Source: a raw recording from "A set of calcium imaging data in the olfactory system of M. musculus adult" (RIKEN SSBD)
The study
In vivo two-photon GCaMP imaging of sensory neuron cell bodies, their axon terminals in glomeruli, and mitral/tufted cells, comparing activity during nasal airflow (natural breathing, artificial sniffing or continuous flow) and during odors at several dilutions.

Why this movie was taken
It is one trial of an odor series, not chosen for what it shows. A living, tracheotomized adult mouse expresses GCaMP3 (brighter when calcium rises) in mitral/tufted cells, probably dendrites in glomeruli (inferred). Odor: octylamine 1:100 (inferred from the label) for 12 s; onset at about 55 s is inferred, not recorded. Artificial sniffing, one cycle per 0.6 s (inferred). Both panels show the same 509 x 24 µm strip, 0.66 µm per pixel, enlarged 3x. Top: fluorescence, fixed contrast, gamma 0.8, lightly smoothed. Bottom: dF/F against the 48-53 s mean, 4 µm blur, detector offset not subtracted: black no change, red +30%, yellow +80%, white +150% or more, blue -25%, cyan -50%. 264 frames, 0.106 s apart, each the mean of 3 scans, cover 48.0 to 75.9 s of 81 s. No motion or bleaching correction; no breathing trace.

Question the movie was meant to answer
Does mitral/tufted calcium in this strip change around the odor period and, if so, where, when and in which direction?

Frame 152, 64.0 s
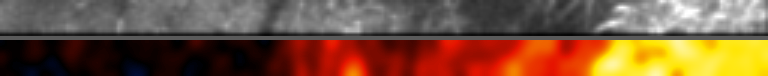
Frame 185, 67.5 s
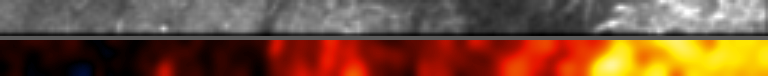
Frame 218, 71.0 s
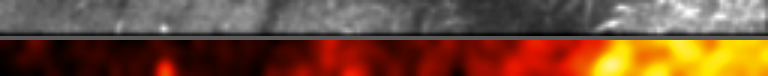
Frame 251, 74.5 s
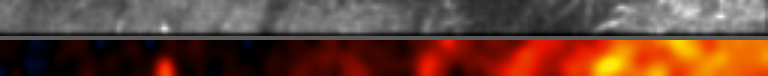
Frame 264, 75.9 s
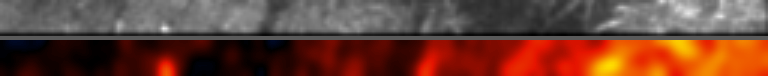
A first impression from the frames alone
Offset in two parts: a fast partial drop, then activity that outlasts the odor by over eight seconds. Seen: the block climbs over several seconds, falls from about +90% to +70% within about a second near 67.5 s, holds near +70% to about 71.5 s, then declines to about +50% at 75.9 s, still pulsing with each sniff. Tissue past the cleft does not follow. Inference: the quick fall shows that indicator decay alone cannot hold the remaining level, so an odor-locked part may ride on a larger persistent part from lingering odor, slow receptor recovery or recurrent excitation among tufts.

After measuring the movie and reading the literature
After the smell ends, brain signal falls twice
When a roughly 12-second odor ends, one active patch of a mouse's smell-processing brain area loses about a fifth of its calcium signal within about a second and then fades slowly, speeding up later, in all four repeats; the pause in between is nearly flat in three of the four.

What cannot be tested comes first. There is no odor trace, no sensory-terminal signal, no clear-air trial and probably only one animal. The cause of the persistence is therefore inference; the time course is not.

The time course is confirmed. In the block at the right of the strip, mitral/tufted calcium stands near +91%, drops to +70% around 67.7 s, stays there to about 71.7 s and is +51% near the end. Across four octylamine trials of this field the drop is 18-26%, above two standard errors in 4 of 4, and the later decline is steeper than the interval after the drop in 4 of 4. That interval is near-flat in 3 of 4 and clearly falling in trial 16. Motion, clipping and general brightness do not account for the step, and the left tissue that never responded shows none.

The fall comes 12.1-12.3 s after the first response in 4 of 4, although the block took 4.1 to 5.9 s to reach half its peak. It follows a fixed event, presumably odor-off, and not the block's own clock.

Three parts of the reading need changing. All five responding regions drop, not the block alone, though outside block and margin the edge is less sharp. Sniff pulses are present before odor, so they are no evidence of persisting odor drive. And a quick partial fall does not by itself exclude slow indicator or calcium clearance.

I tested that last point. A step with a later hinge fits better than two exponentials in 4 of 4 trials and in both panels. A passive decay seen through a saturating sensor also fits worse in 4 of 4, but only by 7-12 BIC units in two trials, so it is weakened and not excluded. Even that model needs calcium to decay over about 14-33 s, and in this trial the block never reached the level seen in others. Continuing drive is the better reading, at about 70%. The fall's exact speed is not determined: the best fit in this trial runs to its limit.

The source of the drive is open. Partial drops in all responding regions favor something shared and peripheral, such as lingering octylamine or slow receptor recovery. A partial rebound of early responders, clear in 2 of 4 trials in the gap and 3 of 4 in the left dendrites, goes against simple washout and may help to flatten the hold. Sniff phase was too clock-sensitive to decide.

The nearest paper opened is PMC8059884, with slow rises and slow post-offset returns in glutamate input to these dendrites. What remains new is the shape, counted in four trials of one field. The probable source paper could not be read.

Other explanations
1. Indicator or calcium clearance alone, including saturation. My earlier statement that passive decay cannot speed up was too strong: a saturating sensor can do that. Fitted, it comes much closer than two exponentials: gray-panel BIC hinge / Hill / two-exponential = -669/-649/-639 (20), -640/-633/-588 (16), -633/-623/-557 (17), -673/-632/-611 (18); same order in dF/F, 4 of 4. For: only 7-12 BIC units behind in trials 16 and 17. Against: 20-44 units behind in 20 and 18; fits press on limits (steepness 4 in all, fast time constant 0.03 s in two); the block peaks at 1.15 in main but 1.41 in trials 16 and 17, so the average sensor was not at its ceiling in main. 20%.
2. Persistence made in the bulb (recurrent excitation, afterimage). For: the partial rebound above; sniff phase after odor differs from before in 4 of 4 at best-fit clock. Against: the phase result depends on clock frequency (shift only about 16 degrees in trial 16 at a 0.006 Hz lower clock), so it does not count; no test requires a bulbar source. 20%.
3. Two-step odor delivery or airflow. Not separable from lingering odor; inside the 50% peripheral share.
4. Near-flat hold = decay plus a rebound shared with early responders. Rebound is 0.011-0.031, block change over the same interval +0.003, -0.077, -0.025, +0.006. Size allows a contribution to flatness; not excluded.
5. Motion, bleaching, display: under 3%. Remaining about 7%: unlisted.

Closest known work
Nearest: PMC8059884 (opened in part): glutamate onto mouse M/T dendrites shows slow facilitating rises and prolonged increases returning slowly after offset; slow rises recruited in weakly responsive glomeruli at high concentration; M/T calcium matches. Same: late slow recruitment, slow return. Left as new: the partial drop, hold and later steepening, seen in one field, and not found in the passages read.
PMC13066794 (opened in part): M/T glomerular calcium; odor information lasts 10-15 s after single presentations; post-odor patterns anticorrelated with odor patterns. Differs: here the same block stays active.
PMC4219419 (opened in part): 15 s odors; some mitral cells show slow rise and slow decay, tufted cells adapt. No two-part offset in passages read.
PMC7378796 (opened in part): sniff-locking in GCaMP signals. PMC3610170 (opened in part): a passage says fluorescence did not fully recover to baseline and was extrapolated exponentially.
PMC3761593 Patterson 2013 (not in collection) and Matsumoto 2009 (reference only): leads by title, unread.

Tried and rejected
Motion, global brightness, clipping as causes of the step: rejected. Two-exponential decay: worse than hinge 4 of 4, both panels, 60 starts. Saturating-sensor passive decay: worse 4 of 4 but close in two; weakened, not rejected. 'Passive decay cannot speed up': withdrawn. 'Roughly half a second': withdrawn, not determined. Flat hold in all trials: withdrawn, 3 of 4 near-flat. Block light spilling into the gap: gap falls while block rises, not the main source. Sniff-pulse size as evidence of persistence: rejected. Sniff phase: inconclusive. Column step vs late decline: r -0.01 to 0.31, no consistent relation. Processing: no projection was made; each frame averages 3 scans and the dF/F is blurred by 4 um, which cannot create a drop seconds apart from a later decline; pixel averaging could mix fast and slow dendrites below the blur, though every column shows the step. The excerpt ends at 75.9 of 81 s, so return to baseline is unseen.

